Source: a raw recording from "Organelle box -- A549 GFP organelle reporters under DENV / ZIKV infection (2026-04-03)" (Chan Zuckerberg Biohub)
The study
Live A549 human lung adenocarcinoma cells, each well carrying one GFP-tagged organelle marker, were imaged in 3D every 6 h on a spinning-disk confocal in two uninfected wells, a dengue-virus well and a Zika-virus well.

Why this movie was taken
It is one of 9 fields from dengue well C5 with the GOLGA2 marker, part of a systematic collection and not chosen for what it shows. Left panel: GFP-tagged GOLGA2, a Golgi marker, in grey. Right panel: label-free phase of the same field, one plane, reconstructed from brightfield. Four frames, at 0, 6, 12 and 18 h after the first; filming began a few hours after virus was added, exact delay and dose not given. Scale 0.352 µm per pixel, about 210 µm per panel side. GFP is a maximum projection that may not span the whole cell depth, shown with gamma 0.7 and fixed contrast; the brightest parts can saturate. No correction for bleaching, drift or focus was added. No channel reports which cells are infected, and cells can move, divide or detach unseen between frames. Fields of one well may overlap and are not independent replicates.

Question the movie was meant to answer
Do the Golgi marker's distribution and brightness, and the cells' shape and number, change or stay the same over 18 h in the dengue-virus well, and how does this compare with the uninfected and Zika wells?

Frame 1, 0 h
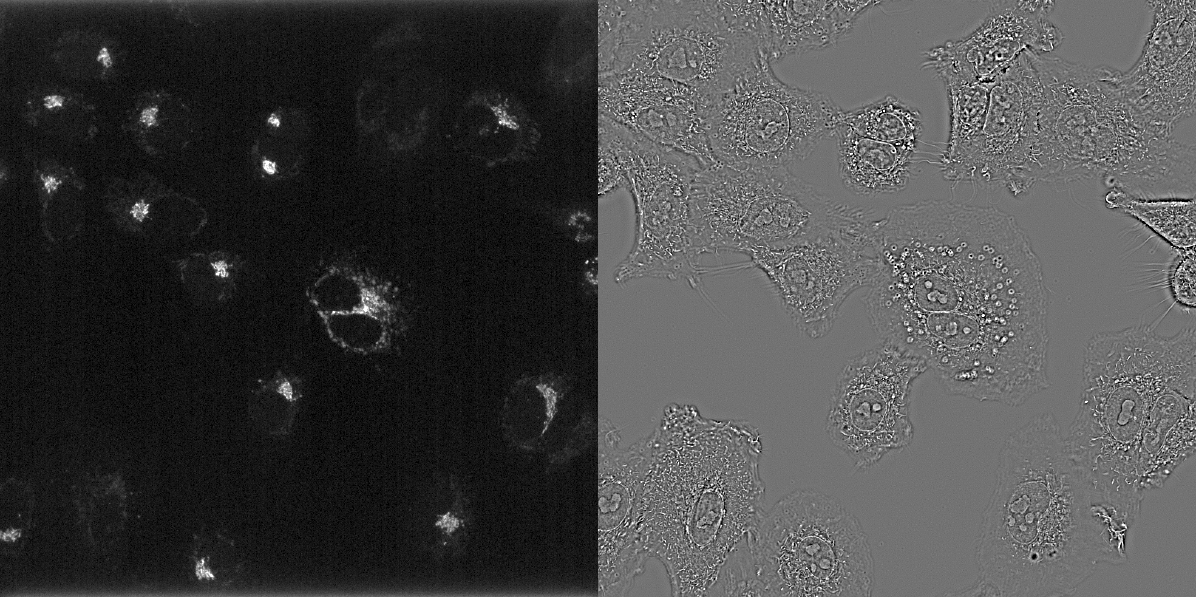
These A549 lung carcinoma cells carry tagged GOLGA2 (GM130), a matrix protein on the cis face of the Golgi, where cargo arrives from the ER. From other work, GOLGA2 helps tether incoming vesicles, while microtubules and dynein gather the stacks into a ribbon beside the centrosome. Dengue virus replicates on and buds into ER membranes, and its particles then mature through the Golgi, so the experiment asks whether infection loosens, scatters or dims this compartment and whether cells change shape or are lost.

A few hours after virus was added, most cells still keep a compact Golgi against one side of the nucleus, with some drawn into a longer strip along it. The cells are mostly flat and well spread, with visible nucleoli and free space between them. Two small, closely apposed cells each hold a tight Golgi and are probably recent daughters.

One large cell with two nuclei differs: its GOLGA2 rings both nuclei and breaks into scattered puncta, and its cytoplasm is full of round vesicles or droplets. Infection could do this, but so could failed cytokinesis or stress, and nothing here reports virus. Several cells show very little GOLGA2, so expression already varies between cells at the start.

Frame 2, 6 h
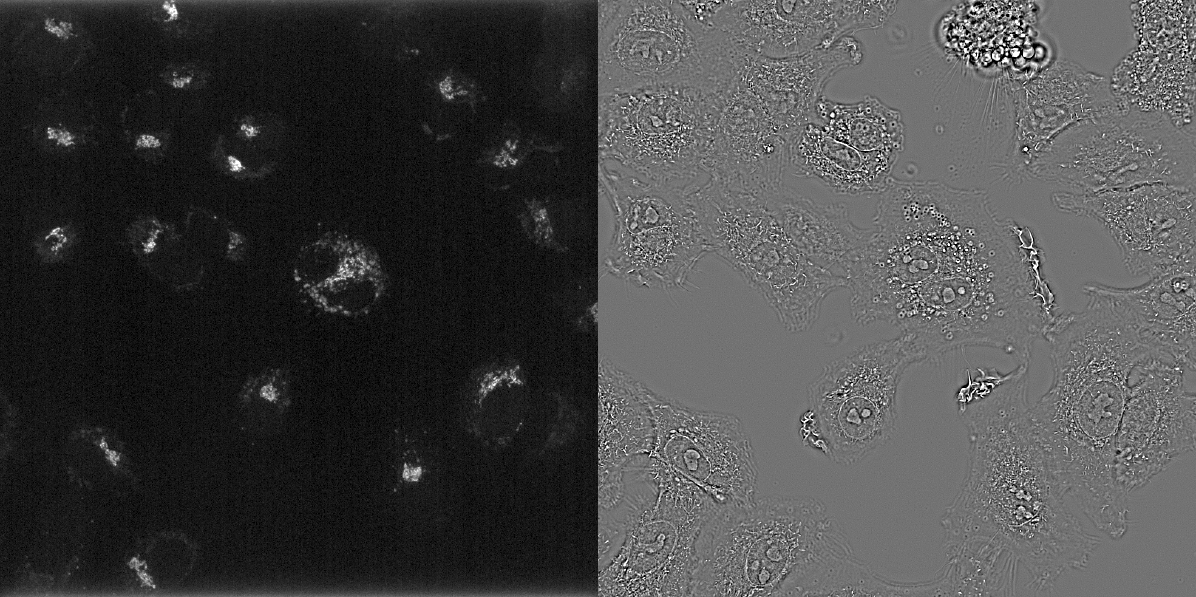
Most cells still hold their Golgi as a single juxtanuclear cluster at 6 h, so microtubule-based gathering of the stacks appears largely intact. Clusters have already loosened a little, their typical radius rising from about 2.4 to 3 µm as their peaks dim by about a quarter. Cells also crawled and reshaped, and Golgi form normally shifts with that. The paired cells remain pressed together, each with its own compact Golgi.

The large binucleate cell keeps one connected GOLGA2 network. The smooth lines that ran around and between its nuclei have become more beaded, but a dense mesh still fills the space between them and its overall extent is unchanged. Its ribbon is perhaps loosening, without clear fragmentation. It stays attached and full of vesicles or droplets.

The clearest change is near the upper edge. The group of very dim cells that stood there at 0 h is gone, and a rounded, heavily blebbed cell is anchored there by fine fibres stretching back over its former ground. It is probably a member of that group and probably dying. It shows almost no GOLGA2, as expected if it started dim, so this need not mean marker loss. Another very dim cell beside the upper edge has turned coarsely granular with a knobbly margin, which may be early stress. Nothing here ties either cell to dengue.

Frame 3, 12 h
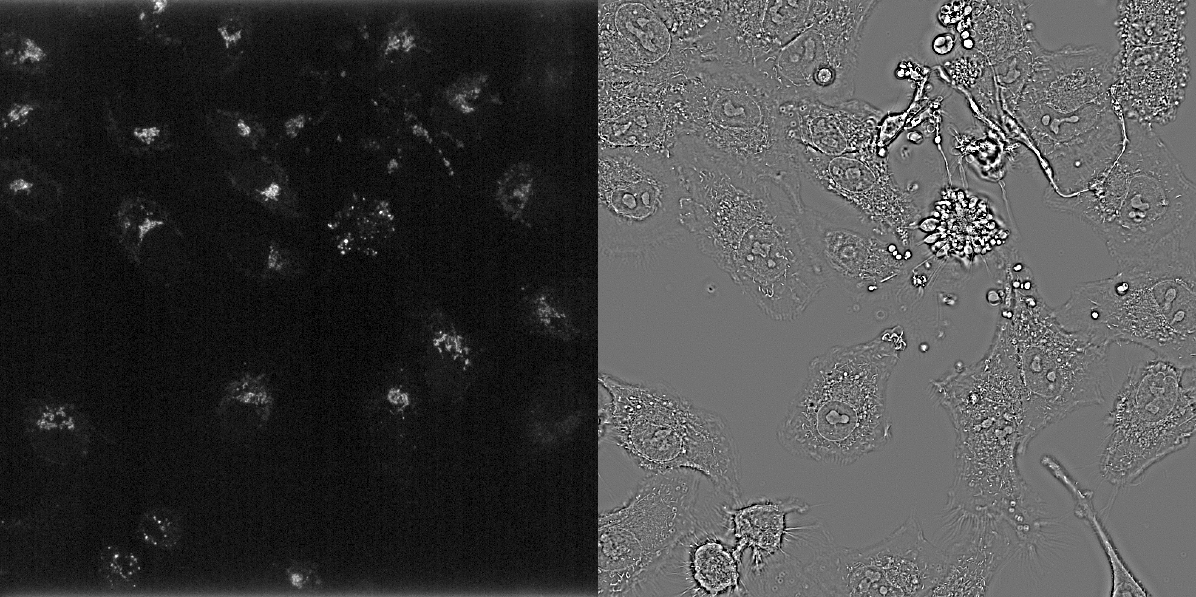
The large binucleate cell has probably died or is dying. It has collapsed from a broad sheet into a rounded, blebbed mass with thin fibres and loose blebs around it. Its GOLGA2 network is gone, leaving scattered, unequal puncta that hold roughly a quarter of the earlier signal, though a rounded cell may also rise out of the imaged depth. In apoptosis elsewhere, caspases cut golgins, including GOLGA2 itself, and the Golgi comes apart (PMC4707255), so this fragmentation may result from death rather than cause it.

Nearby, shrivelled cell material with long, thin processes, along which GOLGA2 puncta lie, suggests more cells retracting or dying. The small pair that had stayed pressed together probably survives beside it, now flatter and drawn out, each cell keeping a compact Golgi.

Two small, round, spiky cells at the lower edge also hold dispersed puncta, but they are joined side by side and are probably new daughters. CDK1 phosphorylation of GOLGA2 normally helps take the Golgi apart in mitosis (PMC6754406), and it reassembles afterwards.

Most spread cells keep a juxtanuclear Golgi, though clusters are looser and dimmer than at the start. Collapse and death are concentrated in a few cells, and dengue's role remains unproven.

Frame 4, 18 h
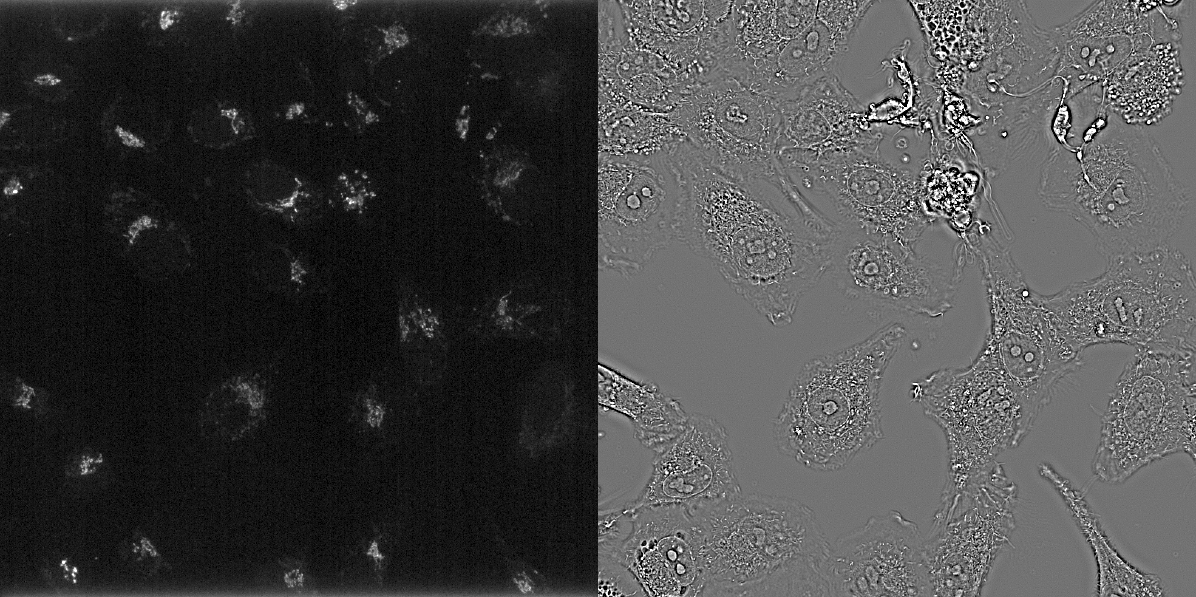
By 18 h most of the spread cells still gather their Golgi beside the nucleus, so this field shows no general GOLGA2 dispersal. The clusters have dimmed, however: in living cells the typical cluster peak is about half that at 0 h and the radius stays near 3 µm. One isolated cell that stayed in place all along shows this well, its tight Golgi having opened into a loose, faint patch. Weaker marker expression, a looser Golgi, bleaching or focus could each contribute. Next to the dead cell, a neighbour's compact Golgi has drawn out into a curved strip along its nucleus, which fits ribbon remodelling better than fragmentation.

The collapsed binucleate cell has shrunk further, crowding its GOLGA2 puncta together. Its tag still glows, so signal alone does not mean a working Golgi. Nearby remnants have condensed into short bodies, some holding GOLGA2.

At the lower edge no round, spiky cells remain; two flat cells there hold juxtanuclear clusters. This supports recent division followed by spreading and Golgi reassembly, though identities are uncertain across 6 h. One of them now carries dark vacuoles beside its nucleus.

Vacuoles also pack a cell near the upper edge and another at the lower corner, so this stress is not confined to the neighbourhood of the dead cells. The very dim cell that was granular from 6 h has now rounded up. Without infection labels, dengue's contribution stays open.

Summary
GOLGA2 marks the cis-Golgi, which microtubules and dynein normally gather beside the nucleus. Dengue, from other work, assembles at ER membranes and matures through the Golgi (PMC7902656), so infection could disturb it. At 0 h most cells held compact Golgi clusters. At 6, 12 and 18 h most still kept a juxtanuclear Golgi, but in living cells the clusters loosened (typical radius about 2.4 to 3 µm) and their peaks dimmed stepwise to about half.

A large, vesicle-filled binucleate cell went further. Its GOLGA2 network surrounded both nuclei at 0 h and was more beaded but still connected at 6 h. By 12 h the cell had probably collapsed and died, leaving scattered puncta with about a quarter of the signal. The remnant was smaller at 18 h. A group of very dim cells was replaced by a rounded, blebbed cell at 6 h, and shrivelled material lay nearby at 12 h. Two round cells with dispersed puncta at 12 h were probably daughters that spread and reassembled their Golgi by 18 h. Vacuole-packed cells appeared at 18 h.

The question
Within this field, distribution stays mainly juxtanuclear but looser, with clear dispersal in the binucleate cell and the probable daughters (12 h). Brightness of the clusters falls. Most cells stay spread while some bleb, shrivel or vacuolate. Roughly 25 attached cells are visible at 0 h and about 30 at 18 h, so number shows no net fall, but movement across the edges was not tracked.

A limited comparison is possible with one field from each uninfected well, one other dengue field and two Zika fields. In the uninfected fields cells multiplied and stayed flat, with mitotic rounding but no widespread blebbing or vacuole-packed cells; their clusters stayed compact, and peak brightness barely changed in one and fell by about a quarter in the other. The other dengue field had blebbed and heavily vacuolated cells by 18 h, and its clusters loosened but dimmed little. Both Zika fields gained blebbed, rounded cells and dimmed by about a quarter. Cell damage thus goes with the virus wells in these fields. Golgi dimming is less consistent, and bleaching or focus may add to it. One well per virus and so few fields cannot prove cause, and infection cannot be assigned to any cell.

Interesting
1. The binucleate cell's vesicles and extended Golgi preceded its probable death (0 to 12 h). Failed cytokinesis, infection or stress might have made it vulnerable. The sequence is clear but the cause is not. Compare the fate of binucleate cells in all wells, with denser imaging, a caspase reporter and dengue NS3 or dsRNA staining.

2. Clusters loosen while staying beside the nucleus. In Vero and BHK-21 cells fixed at 48 h, dengue and Zika gave an expanded, diffuse GM130 pattern, and GOLGA2 mRNA rose in BHK-21 cells at 24 h (PMC8648732). Loosening here could be an early form of that, but the dimming does not match, perhaps because the tag need not follow the native gene. My confidence is low. Stain endogenous GM130 with viral antigen over time. Faint GOLGA2-GFP also outlines several nuclei, perhaps wrapped Golgi or tag on the ER; co-stain giantin, calnexin and lamin.

3. Degenerating cells cluster near the upper centre at 12 and 18 h, but vacuolated cells at 18 h lie both there and at the lower edge. Local viral spread, signals from dying cells or chance could explain the cluster; the scattered vacuoles argue against purely local spread. Map deaths and vacuoles against viral antigen across all fields and wells.

